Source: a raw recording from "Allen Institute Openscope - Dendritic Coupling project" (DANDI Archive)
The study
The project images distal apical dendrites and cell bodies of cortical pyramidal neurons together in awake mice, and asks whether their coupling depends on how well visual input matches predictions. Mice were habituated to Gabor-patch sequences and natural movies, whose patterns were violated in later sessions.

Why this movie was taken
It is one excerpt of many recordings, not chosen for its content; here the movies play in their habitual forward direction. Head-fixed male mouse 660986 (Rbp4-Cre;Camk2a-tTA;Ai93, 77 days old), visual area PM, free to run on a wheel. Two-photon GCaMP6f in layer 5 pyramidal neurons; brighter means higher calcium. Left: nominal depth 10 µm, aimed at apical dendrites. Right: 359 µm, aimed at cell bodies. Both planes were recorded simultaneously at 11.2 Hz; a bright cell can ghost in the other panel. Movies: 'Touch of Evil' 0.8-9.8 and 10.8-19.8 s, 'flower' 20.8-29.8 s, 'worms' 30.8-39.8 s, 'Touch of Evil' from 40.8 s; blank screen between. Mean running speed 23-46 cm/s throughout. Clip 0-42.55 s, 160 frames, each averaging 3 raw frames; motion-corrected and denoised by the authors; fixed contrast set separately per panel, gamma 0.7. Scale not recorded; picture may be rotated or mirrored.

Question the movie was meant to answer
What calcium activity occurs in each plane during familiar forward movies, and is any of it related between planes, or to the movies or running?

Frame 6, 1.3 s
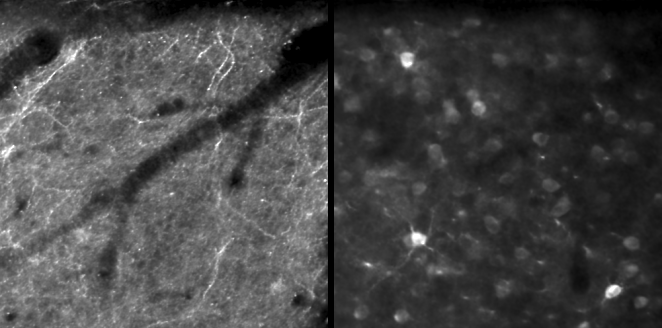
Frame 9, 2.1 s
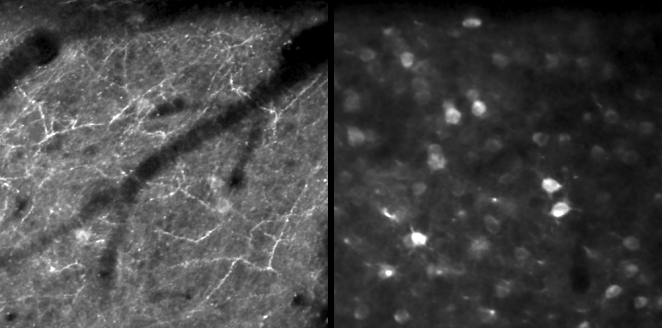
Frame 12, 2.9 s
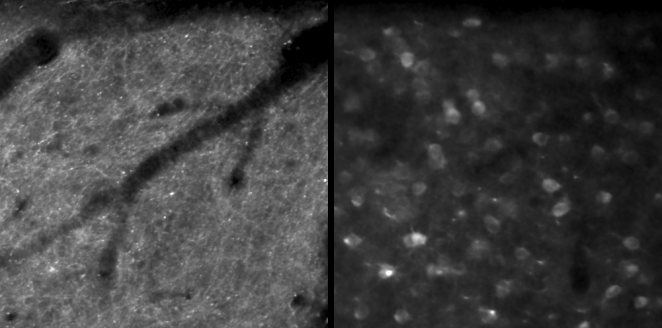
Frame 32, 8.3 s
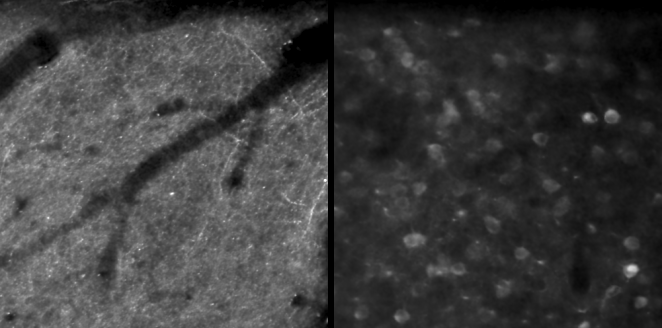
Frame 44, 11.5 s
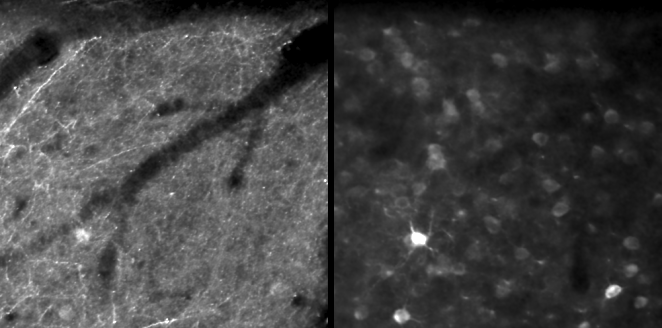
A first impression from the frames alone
Repeats of one film swap responses between neighbouring layer 5 cells, with the back-to-back repeat as the odd one out. The notes stress how similar the three 'Touch of Evil' volleys are, but the close-ups show a structured difference. In the touching pair, the lower cell is bright at 1.3-2.4 s and again, more moderately, at 41.2-41.5 s while its partner is dim. In the second showing the upper cell bursts with filled processes (12.0-12.3 s) and the lower stays dim. The crescent and the ring soma beside it behave alike: crescent bright and ring dim at 2.1-2.4 and 42.5 s, ring bright and crescent weak at 11.8-12.0 s. The top soma leads only the first volley. The lower-edge soma is absent from the first but strong in the second and third. The second showing alone is known to follow the same film directly. Inference: some cells follow the film, while others may depend on what came just before, as adaptation or a local prediction would produce, with inhibition perhaps swapping close neighbours. Trial-to-trial noise with three onsets is the main alternative.

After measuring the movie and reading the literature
Repeat film responses vary; no clear history rule
When a mouse saw the start of one film clip three times, only 11 of 38 responding cell-sized spots answered every time; the rest dropped in and out across all three showings, with no sign that the repeat straight after itself was special and only weak, inconclusive hints that neighbours take turns.

What cannot be tested here comes first: session-long onsets sorted by preceding film, and gaze or pupil. One back-to-back showing is all there is, so the cause of the variation is untested.

Layer 5 cells in area PM answered the opening of 'Touch of Evil' three times. Variation between showings is real. In a touching pair the lower cell fired in showing 1 and the upper in showing 2; a ring-shaped soma fired only in showing 2, a top soma only in showing 1. Frames are steady to 0.1 pixel.

Two parts of the description fail. The lower pair cell peaked 0.66 s before the third film began, and its later glow is the tail. The crescent answered all three showings, at about a third of its strength in the second.

Of 38 responding regions, 11 answered every showing. The other 27 differed in showing 1, 2 or 3 in 12, 9 and 6 cases, so the back-to-back showing is not special by count, nor by similarity (r 0.39, 0.44, 0.46), though the interval allows a moderate effect. Two days later, with 'flower' before the film, the ring still fired strongly. That contradicts the history rule for this cell. Six of seven cells unique to showing 2 were silent then, as the rule predicts, but so were seven of eight unique to showing 1; the mouse was nearly still that day and few cells answered.

Neighbour opposition is unresolved. Within 20 pixels it is not significant (p = 0.16; 0.36 with the fourth showing). Leaving out the very closest pairs, some distance bands reach p 0.007-0.05, and ring and crescent alternate in all four showings. The bands were chosen after looking, the effect shifts with background correction, and one planted swap is found in only 18 of 60 runs, so absence is not shown either. Opposition would not reveal inhibition.

Averaging three frames and the authors' denoising could soften timing, and the third showing is cut at 1.75 s, hiding later responses. Neither readily makes one cell bright beside a dim one in the same frame; raw data were not available to check denoising.

The best account is a core of repeatable cells with ordinary variability in the rest, as published for V1 films (PMC8397750). This covers one mouse and one film. Other mice's repeats were too unreliable to test it. No paper on this dataset was found.

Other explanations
1) Preceding-film dependence: about 0.08. For: the silent showing-2-only ROIs above; one back-to-back pair elsewhere (flower 1-2) reaches full-time r 0.29. Against: 9 of 27 changing ROIs are showing-2-odd, which is chance for three showings; ring fires after 'flower'; in mouse 644972 worms 2-3, both preceded by worms, gives 0.02 while worms 1-2 gives 0.22. A small subset cannot be excluded, and the film before showing 1 is unknown.
2) Local opposition between close neighbours: about 0.12. For: ring and crescent alternate in 4 of 4 showings (r = -0.95), though crescent is dim on the later day; 3 of 3 pairs at 14-20 px negative (p about 0.02); post hoc bands p 0.007-0.05. Against: overall p = 0.16 and 0.36 within 20 px; depends on band, neuropil and correction; whole-trace r of ring/crescent is 0.01, of the pair 0.05. Opposition would not by itself show inhibition.
3) Artefact: about 0.02 for the main contrasts. Motion at most 0.1 px, and bright and dim cells share frames. Neighbour blur entering the background ring could create false opposition, but it persists weakly without subtraction. Bleed may explain small co-rises.
4) Running: 30-37 cm/s around showings 1 and 2, about 38-46 at 3, near 0-4 on the later day; not separable from trial with these numbers.

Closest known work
Nearest: PMC8397750 (opened at passages): V1 responses to repeated films are sparse episodes, precise in time and varying in strength across trials and weeks. Same: time-locked responses that vary between repeats. Differs: V1, not PM layer 5; the passages read do not test preceding film or neighbour swaps. Left as new: only the unproven history and opposition ideas, plus another area and layer. PMC8397766 (opened at passages): trial-to-trial variability and drift of film responses in V1. PMC4040453 (opened at passages): V1 response variability (Fano factor 1.39) and distance-dependent noise correlations; tuning by direction, not films. PMC10860604 (opened for a word search only): related OpenScope pattern-violation work. PMC10192216 (abstract only): related OpenScope dataset.

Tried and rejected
Thresholds 0.1-0.3: odd-showing counts 12/13/10, 13/11/7, 12/9/6, 8/11/7, so no robust odd one out. Four-showing comparison: the odd one out is the later day (index 0.18), not showing 2. Neighbour opposition under four background corrections and after removing each showing's median: p from 0.015 to above 0.3. I dropped two earlier arguments: that six silent cells say nothing, and that planted swaps are always detected. Crescent as part of the ring cell: traces uncorrelated (0.01), and it looks like the rim of a separate blurred profile. The lower pair cell peaked around film changes at 40.14 s here and 30.24 and 40.94 s two days later, but not at every film end; not pursued.

